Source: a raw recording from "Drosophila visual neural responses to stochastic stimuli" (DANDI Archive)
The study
The authors manipulate ion channel expression in single cell types of the fly's motion-detection circuit and ask how the timing of excitatory and inhibitory inputs relates to the speed tuning of direction-selective T4 (light edges) and T5 (dark edges) cells. T4 receives excitation from Mi1 and Tm3 and inhibition from Mi4 and the amacrine cell CT1.

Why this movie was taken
One of many recordings across manipulated and control flies, not selected for its content and possibly uneventful. This living female has RNAi against the calcium channel cacophony in CT1; T4 and T5 in the optic lobe express GCaMP6f (brighter as calcium rises). Left: fluorescence, fixed contrast. Right: dF/F against each pixel's 25th percentile in this clip, black -39.8%, white +312.6%, dim pixels damped. The session included sine-wave gratings, but stimuli and their times in this clip are not stored. Clip 0-59.69 s, 195 frames, each averaging 4 raw frames (about 0.31 s at the stated 13 Hz; a series header says 3 Hz, taken as an error). Only raw frames 1-780 of 12762; 1 px smoothing; stored frames appear already motion-corrected, which can leave black margins and jumps; no bleaching correction. Horizontal stripes or uniform flicker are probably stray stimulus light. Scale not recorded; orientation may be rotated or mirrored.

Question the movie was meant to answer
How do T4 and T5 calcium signals behave during visual stimulation when cacophony is targeted in CT1?

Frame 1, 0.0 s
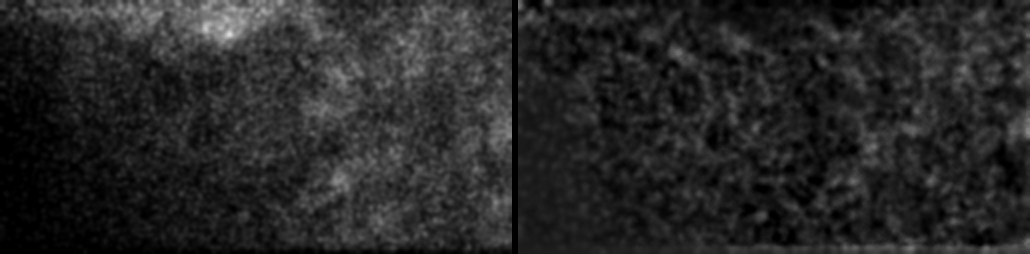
T4 and T5 neurons, the fly's first strongly direction-selective cells on the ON and OFF motion pathways, carry the GCaMP6f seen here. T4 dendrites lie in the innermost medulla and T5 dendrites in the first lobula layer. Both send axons into the lobula plate, where cells preferring each of four directions end in separate layers. From other work, T4 combines fast central excitation from Mi1 and Tm3 with offset inhibition from Mi4 and CT1, and T5 also receives CT1 input. CT1 is a GABAergic amacrine cell whose many terminals act almost independently [PMC7069908]. Cacophony is the main presynaptic calcium channel [PMC9352347], so its knockdown should reduce GABA release and could weaken null-direction suppression or shift speed tuning. Only T4/T5 calcium is visible, so CT1's output must be inferred.

At present the labelled neurites sit near baseline. Fluorescence is strongest in a patch at one edge and in diffuse, patchy neuropil across half the field, fading opposite, where labelled processes are probably sparse, dim or partly out of focus. The bright patch has no matching dF/F rise, so it more likely reflects dense or strongly expressing processes than current activity. The faint dF/F mottling, including in the close-up, is mostly indistinguishable from photon noise. Individual cells and lobula plate layers cannot be assigned.

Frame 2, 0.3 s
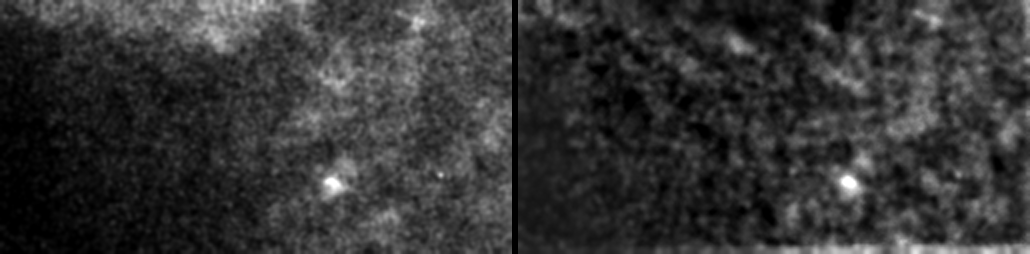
T4/T5 neurites across the brighter neuropil take up calcium together within one frame, and one small site does so far more strongly. The brighter neuropil's mean fluorescence rises by about a third, and dF/F exceeds 30% over roughly two-thirds of it, against a fifth at 0.0 s. The strongest site, already faintly raised, climbs about 2.5-fold in 0.31 s to more than four times its resting level, and a smaller neighbour rises more weakly. GCaMP6f is fast enough to report such a step. The dim region barely changes, which argues against uniform stray light or a change of gain.

A shared visual drive is likely, with the strongest spot probably a terminal, varicosity or small cluster that was driven hardest. Other flies of this dataset, controls included, also brighten as their clips begin, so stimulus or scan onset may be the trigger. Movement may contribute: the changed edge patch and new bright margin show that the tissue shifted, so a strongly labelled process may have entered the focal plane. A GCaMP-like decay at a fixed position would favour calcium. One event cannot reveal whether CT1 inhibition is weakened.

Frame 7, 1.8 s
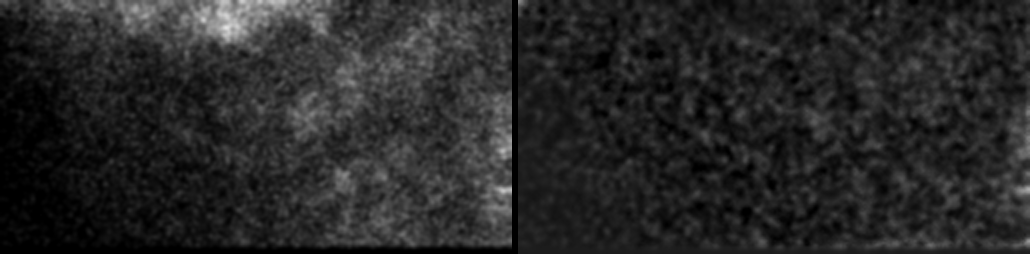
The T4/T5 neuropil is returning to rest together with its brightest site, which strengthens the calcium interpretation. The site's excess signal falls steadily, halves by about 1.0 s, and its dF/F is almost indistinguishable from background by 1.8 s; the surrounding neuropil relaxes to its starting level over the same time. A faint fluorescent structure remains at nearly the same position. A steep rise with a roughly one-second decay suits GCaMP6f after a brief calcium entry, with calcium then probably buffered and pumped out of the process. Small tissue shifts still alter the frame edges, so focal movement may contribute, including to the brighter edge patches at 1.8 s, which have little dF/F counterpart away from the margin.

A second, weaker site nearby brightens at 1.2-1.5 s and is gone by 1.8 s. Its delay could reflect a stimulus reaching another retinotopic column later, or an independent spontaneous event. The common decline of site and neuropil suggests that one short drive reached many cells and then ended. Without stimulus times, this cannot be linked to weakened CT1 inhibition.

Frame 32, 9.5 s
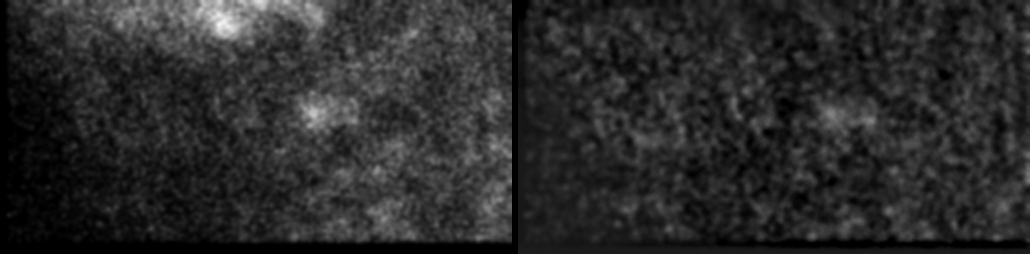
The T4/T5 population stays mostly near baseline, with small groups of neurites raising calcium briefly and at different times. None of these rises approaches the 0.3 s event. A site low in the labelled neuropil brightens at 5.5 s, and by 7.1 s activity has moved to a more central cluster and a short, thin process. These have faded by 8.3 s. A small group in the dim region rises at 8.6-9.2 s, so labelled processes do reach there. A central group starts to build at 8.9 s and by 9.5 s forms a pair of neighbouring spots, overlapping a structure already faintly visible at 1.8 s.

The large bright patch keeps its shape and shows little dF/F change, supporting its reading as dense or strongly expressing processes. Its stability also argues against a large focus change causing the 9.5 s rise, although small shifts may contribute, especially to the margin signal at 4.3 s.

The earlier sites follow no clear sweep and could be weak retinotopic drive or spontaneous activity. The last two arise just as the background outside the arbors begins to lift, probably light leaking from a brightening display, so they are more likely visually driven. Nothing here isolates an effect of CT1 knockdown.

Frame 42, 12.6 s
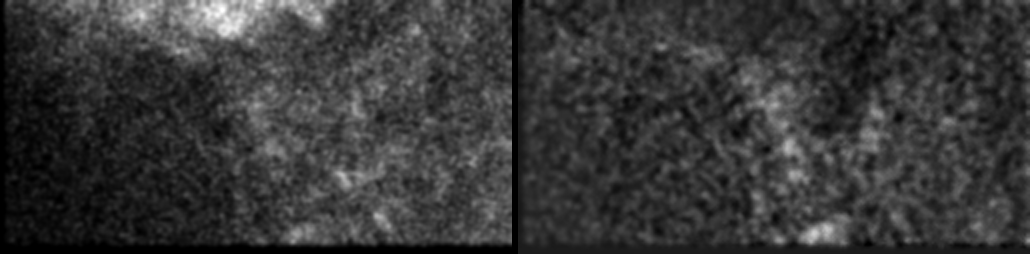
T4/T5 neurites now activate in sequence, the first clear sign of retinotopic drive. While the central cluster stays raised, a thin process at the far side of the dim region brightens at 10.8 s and two compact spots flare there at 11.1 s. A broken band of activity then advances at a roughly steady pace through 11.7 and 12.0 s, reaching the border of the brighter neuropil by 12.6 s while calcium falls behind it. Fine branches within the band and the stable edge patch show that stray light or whole-tissue movement did not make it.

A uniform background does rise at the same time, about doubling since 8 s. It probably is light leaking from a brightening display, which would make the stimulus a light edge or broad bright bar crossing successive columns. T4 cells, which respond to moving brightness increments [PMC5582866], are then the likelier responders. A second group near the centre brightens in place from 11.1 to 12.0 s and fades, so not all activity belongs to this sweep.

Other flies of this dataset, controls included, show a moving front at nearly the same time, which favours a common stimulus over spontaneous firing. Local responses evidently persist with CT1 knockdown, but weakened null-direction inhibition cannot be judged from one direction.

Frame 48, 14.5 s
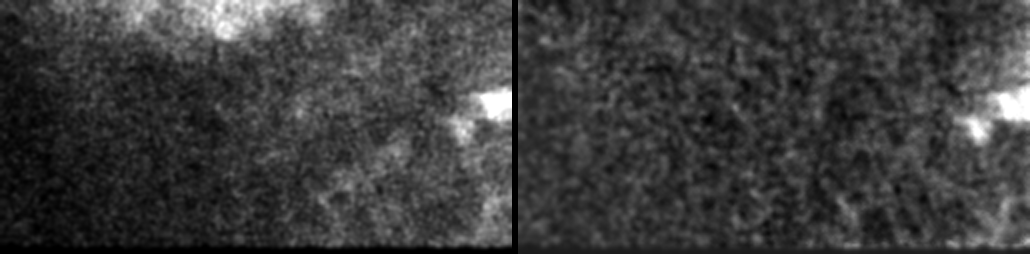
The sweep of T4/T5 activity passes the border of the brighter neuropil, and a much stronger local calcium rise follows at the far edge. At 12.9 s the band tightens into a thin, beaded arc along the border, as if a row of neighbouring processes were active nearly together. It fades by 13.2 s and is gone by 13.5 s. Beyond it only a weak, diffuse rise remains in the deeper neuropil through 13.8 s.

At 14.2 s neurites at the far edge of the labelled neuropil start to brighten, and by 14.5 s dF/F reaches the display ceiling there and in an adjoining lobe, with a weaker diffuse rise around them. The bright patch barely changes, which favours calcium entry over movement, although the source extends out of view. The place and timing suit the same edge reaching columns farther along its path, with few responsive processes in between. The lack of a sharp front across the gap leaves a separate stimulus phase or spontaneous firing possible. CT1's contribution remains unresolved.

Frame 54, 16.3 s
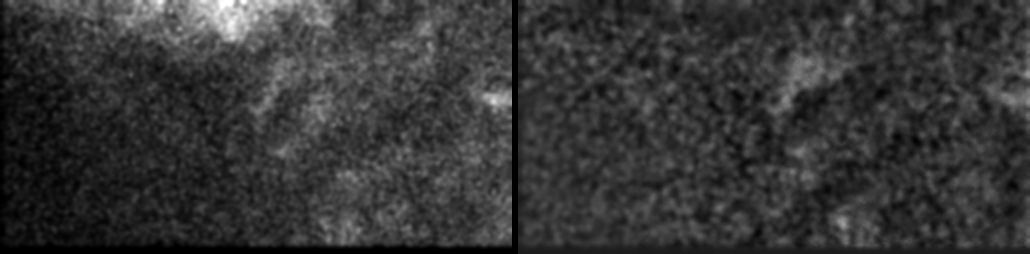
The strongly activated T4/T5 neurites at the far edge are clearing their calcium, and a new group is just switching on near the centre. Both edge sites drop sharply by 14.8 s. The adjoining lobe is nearly at background by 15.4 s, whereas the main site keeps a small raised core to 16.0 s and only a faint trace at 16.3 s. The slow tail suggests a larger calcium load there or some continued weak input, though small shifts at the frame edge could distort it.

The rest of the neuropil stays quiet until 16.3 s, when oblique, elongated processes along the border of the brighter neuropil brighten within one frame, with weaker spots farther along it. The bright patch is steady, so calcium entry is likelier than movement. This is close to where the 12.9 s arc formed, so the same columns may be driven again, but one frame shows neither direction nor persistence. An effect of CT1 knockdown still cannot be judged.

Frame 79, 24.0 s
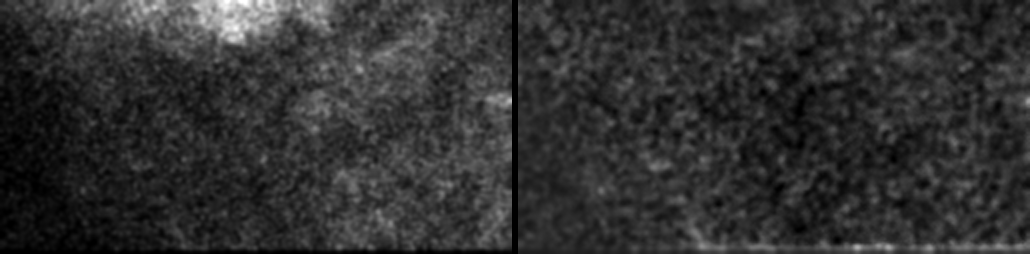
T4/T5 neurites along the border of the brighter neuropil are activated again and again, and then activity begins at the far side of the dim region. The oblique border group rises at 16.3, 17.2, 18.2 and 20.0 s, falling close to background between the later peaks; from 17.5 s it has the form of a short hooked or slightly curved process. The far-edge site also flares briefly again at 16.9 s. A compact site deeper in the labelled neuropil is raised at 17.5 and 18.8 s, and is gone by 20.3 s. These rises, about 1-2 s apart, come while the leaked background is high and steady, so they are not matched to a change in overall display brightness. Repeated local input, recurrent firing or a process drifting in and out of focus could explain them.

From about 22 s the uniform background falls. At 23.1-23.4 s a compact group at the outer dim region brightens, close to where the 11.1 s sweep started; by 23.7-24.0 s it has faded and a weaker, diffuse rise lies farther toward the border. This is probably a darkening edge entering the same columns from the same side, with OFF-responsive T5 cells the likelier source [PMC5582866]. The brighter neuropil is still quiet. CT1 inhibition cannot be tested without identified cells.

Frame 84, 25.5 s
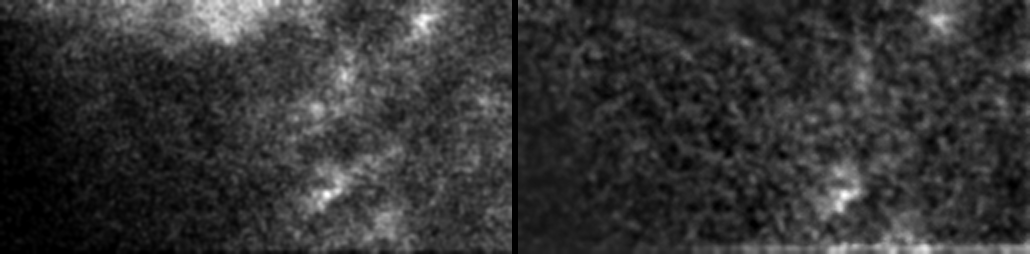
T4/T5 activity sweeps in from the dim region, and several groups in the brighter neuropil then take up calcium almost together. A weak rise near the lower margin at 24.3-24.6 s lies ahead of the site active at 24.0 s and moves toward the border, which it reaches by 24.6-24.9 s. By 25.2 s small central spots and a site near the far upper edge begin to brighten. At 25.5 s that upper site strengthens, while an oblique, irregular group along the border jumps to the strongest dF/F within one frame. Weaker spots lie between them and near the lower margin.

The order repeats that of 11-13 s, from the dim region to the border, but the leaked background is now falling. A dark edge travelling in the same direction is the likeliest cause, and T5 the likelier responder. The front is fainter than the earlier one. Other flies in this dataset also respond as the background falls at this time, so a shared stimulus is likelier than spontaneous firing. Slight changes in the bright patch and margins allow some focal movement, especially for spots with weak dF/F. CT1's effect remains untested.

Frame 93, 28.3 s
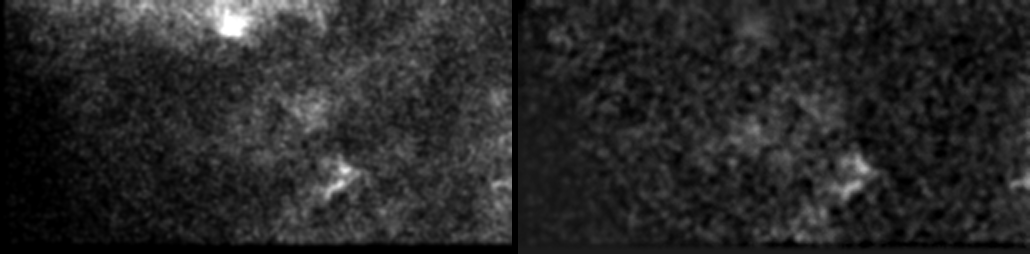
T4/T5 neurites stay active for over two seconds, as separate groups peak in turn. The far upper site is strongest at 25.5-26.5 s. Signal also builds in the central neuropil, first on its near side at 25.8 s and then farther toward the dim region by 26.5 s. This hints at drive passing across columns, though less clearly than the 11-12 s sweep.

The oblique border group lengthens at 25.8 s, weakens by 26.5 s, then strengthens into a compact cluster at 27.4-27.7 s, leaving a forked process at 28.3 s. Two peaks under 2 s apart are too far apart for one brief GCaMP6f transient, so these neurites were probably driven twice. The leaked background has nearly settled at its low level by then, so no further change in overall display brightness accompanies the second peak; continued local input in the dark phase or bursting would both fit. Neurites at the far edge rise at 27.1 s and mostly clear by 28.3 s.

A spot within the bright patch also brightens from 27.1 s, so that patch is not entirely inactive; its dF/F rise is small, and a margin shift leaves movement possible. CT1's role remains untested.

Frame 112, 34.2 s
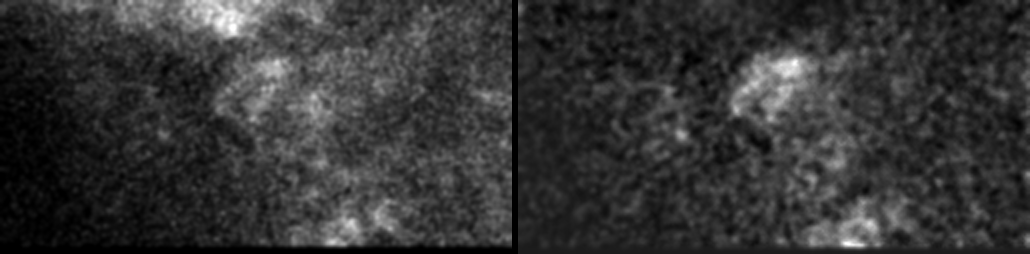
T4/T5 activity drifts slowly across neighbouring neurites toward the dim region, then a different group switches on. The border cluster weakens by 29.2 s and is lost by 30.2 s, as central processes brighten. By 31.4 s these form an oblique row of short segments. At 32.3 s the segment deepest in the labelled neuropil has cleared while the dim-side end peaks, leaving a trace there at 33.2 s. The shift takes several seconds, against about two for each earlier sweep to cross the dim region, while the leaked background stays at its low level. A site on the dim side was also active by 29.8 s. This looks more like prolonged, overlapping activity in the dark phase than a passing edge, and it gives no cell's direction preference.

The background starts to climb again at about 33 s. Far-edge neurites flare at 32.9 s, and from 33.8 s a larger, arched group beside the bright patch brightens together with neurites near the lower margin, peaking at 34.2 s. A new light edge probably drives them, this time reaching the deeper neuropil before the dim region. The tissue shifted around 33.2 s, so focal movement may contribute, most of all at the far edge. Neither event isolates CT1's inhibition.

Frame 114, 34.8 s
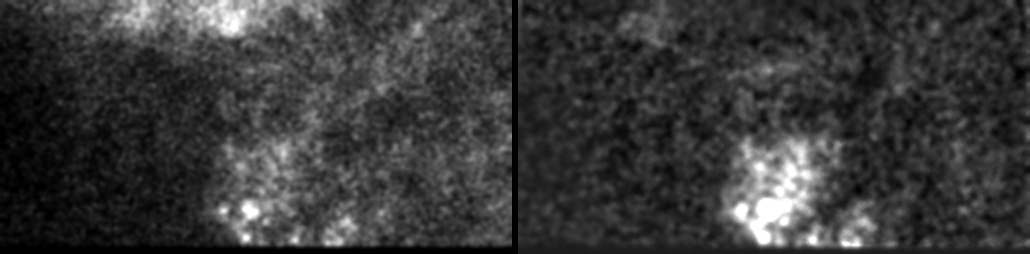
T4/T5 neurites along the border of the brighter neuropil are strongly recruited as a front of calcium moves from the deeper neuropil toward the dim region. By 34.5 s the arch is fading while a branching chain of processes below it jumps to high dF/F within one frame. By 34.8 s the chain's upper end has dimmed, and the peak lies in a dense cluster of beads near the margin and nearer the dim side, probably varicosities or fine arbor branches, surrounded by diffuse signal that suggests many neighbouring processes were engaged.

The arch, chain and cluster are probably parts of one bowed front crossing successive columns, in roughly the opposite direction to the 11-12 s sweep. Neurites farther along the margin stay active after it passes, so some cells respond longer. The leaked background is rising as it did then, so this is probably another light edge, with T4 the likelier responder.

The arch and upper spot fade faster than the roughly one-second decay seen earlier, so a focal shift may have swapped some processes. The bright patch changes only modestly, however, and fluorescence rises locally, favouring real calcium entry. Strong excitation persists, but CT1's influence on it remains untested.

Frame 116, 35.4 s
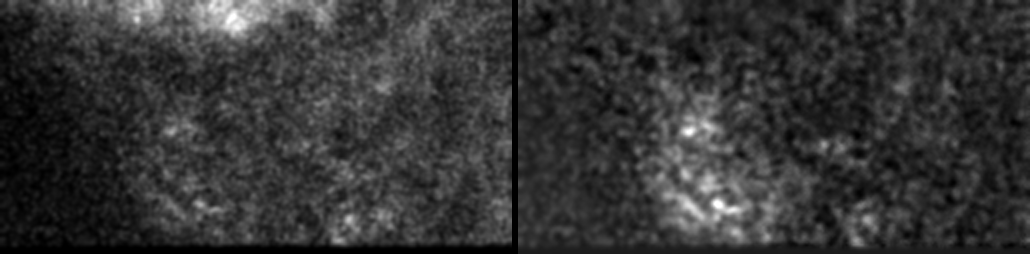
T4/T5 neurites are now recruited in order from the border of the brighter neuropil out into the dim region, continuing the front in the direction opposite to the 11-12 s sweep. At 35.1 s the dense cluster has shrunk, and the strongest rise lies in a neighbouring curved group nearer the dim side. By 35.4 s that group has largely cleared, while thin segments and a small spot still farther out carry a weaker signal. The bright patch and the neurites farther along the margin stay in place, so tissue sliding cannot explain the displacement.

A moving light edge probably drove successive columns, since the leaked background is about half-way up its rise, as it was at 11-12 s. The weakening may mean less drive or sparser labelled processes. The same region has now carried brightening-phase sweeps both ways, so the stimulus probably reversed direction and intermingled cells with opposite preferences answered it. Control flies of this dataset, whose CT1 was not targeted, show the same reversal between these two times. The reversal is therefore no evidence for weakened null-direction suppression, which unidentified cells could not show anyway.

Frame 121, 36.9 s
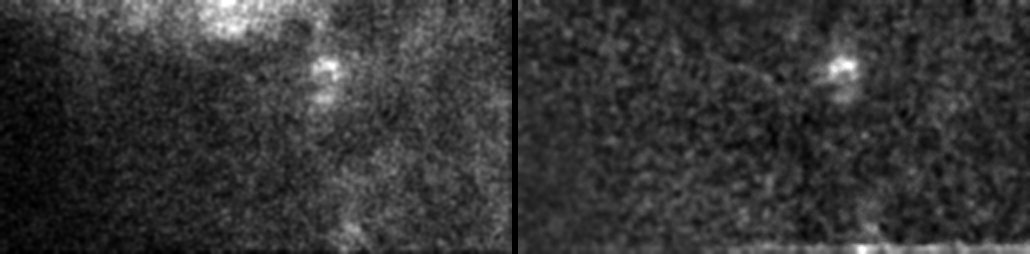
The T4/T5 sweep runs on into the dim region and dies out there, while calcium rises in a separate group beside the bright patch. The active band moves farther out at 35.7 and 36.0 s, losing its sharp segments and becoming diffuse. Only a weak outer strip remains at 36.3 s, and by 36.9 s the band is gone. Tissue vacated by the band falls back to baseline behind it, so each set of processes was driven only briefly, as expected if an edge crossed successive columns and then left the responsive area.

The new group appears faintly at 36.3 s, forms a small hook at 36.6 s and is a bright two-part cluster at 36.9 s. This stepwise build-up in one place suggests continuing excitation. It lies close to the arch active at 34.2 s, but it starts after the front has left, when the leaked background has almost finished rising. A lasting response to the brightened field or local spontaneous firing is therefore likelier than a second edge. The bright lower margin suggests a tissue shift, but cannot easily explain so local a rise. CT1's effect remains untested.

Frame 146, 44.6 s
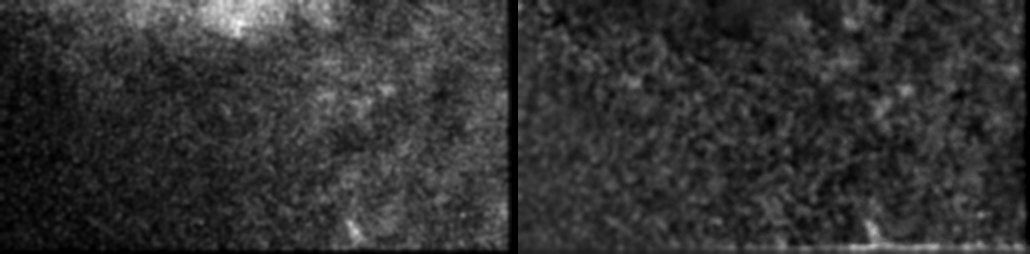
The same small group of T4/T5 neurites beside the bright patch stays active for several seconds with uneven strength, while most of the population stays near rest. The two-part cluster from 36.9 s remains well raised to 39.1 s, dips at 39.4-40.0 s, recovers at 40.6-40.9 s, sinks to a low point at 42.2 s, returns at 43.4-43.7 s and has nearly cleared by 44.6 s. Its cap-and-lobe shape recurs, so these are probably the same processes. The maxima are irregular, and the leaked background is high and almost flat throughout, so nothing points to regular grating cycles. Prolonged drive from the bright phase with bursting on top would fit, though local features that leave overall brightness unchanged could also act.

A neighbouring site deeper in the neuropil is active at 38.2 s, and faint spots near it remain at 44.6 s. Beads in the dim region are active from about 38.2 to 40.3 s. Neurites near the lower margin rise repeatedly, at 38.8-39.1, 40.9, 42.5 and most strongly at 43.4 s, and retain a thin trace. The steady bright patch favours calcium over movement, although the tissue shifts by 44.6 s. Recovery by the end shows that excitation terminates, but does not test CT1 inhibition.

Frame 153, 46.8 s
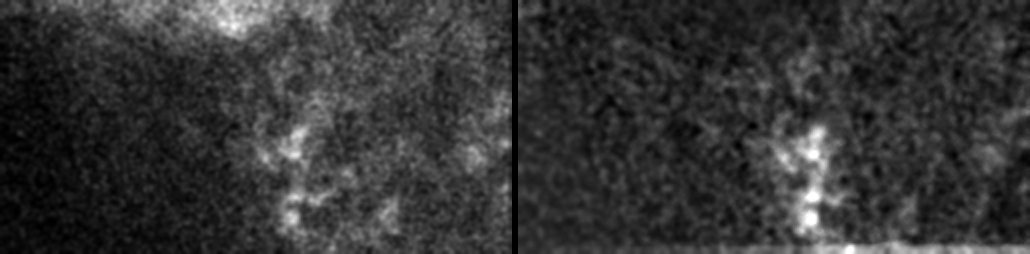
T4/T5 neurites pass through a brief, weak bout near the lower margin, fall almost to rest, then fire strongly along the border of the brighter neuropil. The thin trace at 44.6 s fades as a neighbouring forked process rises, peaking at 45.2 s with a diffuse oblique strip in the central neuropil. Both weaken by 45.5-45.8 s, and little remains at 46.2 s.

Faint scattered spots appear near the border at 46.5 s. By 46.8 s a beaded, branched chain has jumped to high dF/F, with only weak rises elsewhere. The beads are probably varicosities or fine branches of adjacent processes depolarized nearly together, in much the same zone as the 34.5 s chain. The leaked background has been falling since about 45.5 s, so a dark edge is the likely drive, and OFF-responsive T5 cells the likelier source, whereas the 34.5 s chain came with brightening. The quiet gap prevents reading a sweep from the earlier site.

The widened bright margin shows tissue shift, so a focal contribution is possible; the nearly unchanged bright patch still favours calcium entry. CT1's effect remains untested.

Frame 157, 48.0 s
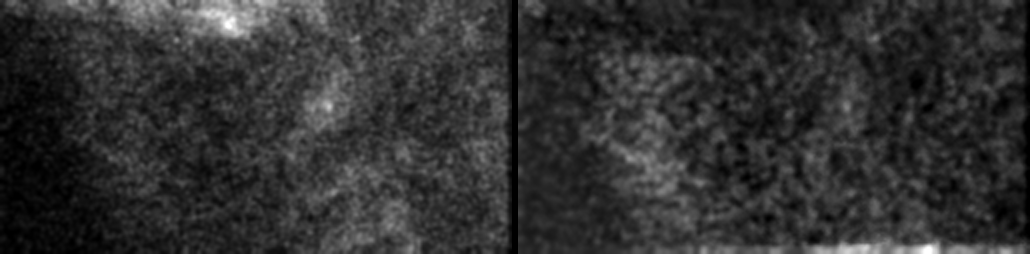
T4/T5 activity again sweeps from the border of the brighter neuropil into the dim region. By 47.1 s calcium has fallen through most of the beaded chain, and the strongest rise is a diffuse cluster displaced toward the dim side. At 47.4 s the front is at its weakest, as thin fragments and a faint rise just inside the dim region. A weak band then appears well inside the dim region at 47.7 s, becoming broader and farther out by 48.0 s as the border chain returns to baseline. Neighbouring strips peak one after another at 47.4, 47.7 and 48.0 s, so the front is continuous.

The route, direction and roughly one-second passage resemble the 35 s sweep, but the leaked background is now half-way down instead of half-way up. A dark edge moving in the same direction as that light edge probably caused it, with T5 rather than T4 the likelier responder. The broad, faint outer signal probably comes from many sparsely labelled or weakly driven processes; its changing position rules out uniform stray light. Other flies of the dataset, controls included, show a front at this time too. This strengthens the case for visual drive, but leaves CT1's contribution unresolved.

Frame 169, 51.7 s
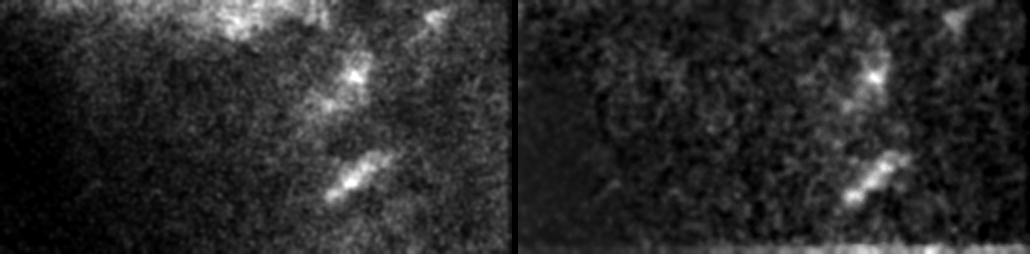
T4/T5 neurites fall briefly to rest, then several separate groups switch on and stay active for about two seconds. The outer dim-region band is nearly gone by 48.6 s, completing that sweep. At 49.2 s calcium rises at the far edge and along a thin process at the far upper site. That upper site peaks at 49.5 s, the border group rises from 49.8 s, and by 50.5 s an oblique central row has joined.

The groups overlap and form no clean front. By 51.7 s the border group has become a strong, straight, beaded process and the central row has a compact peak, while the upper site is weaker. Continued excitation is likelier than slow GCaMP6f decay, because both strengthen late. The changing sharpness suggests some focal movement.

The upper site and border group were also active together at 25.5 s and at 0.3 s. As at 25.5 s, they switch on while the leaked background is reaching its low level, although the preceding sweep then ran the other way. They therefore probably respond to darkening or the dark phase itself, which favours T5, and not to one direction alone. This supports visual drive but does not test CT1 inhibition.

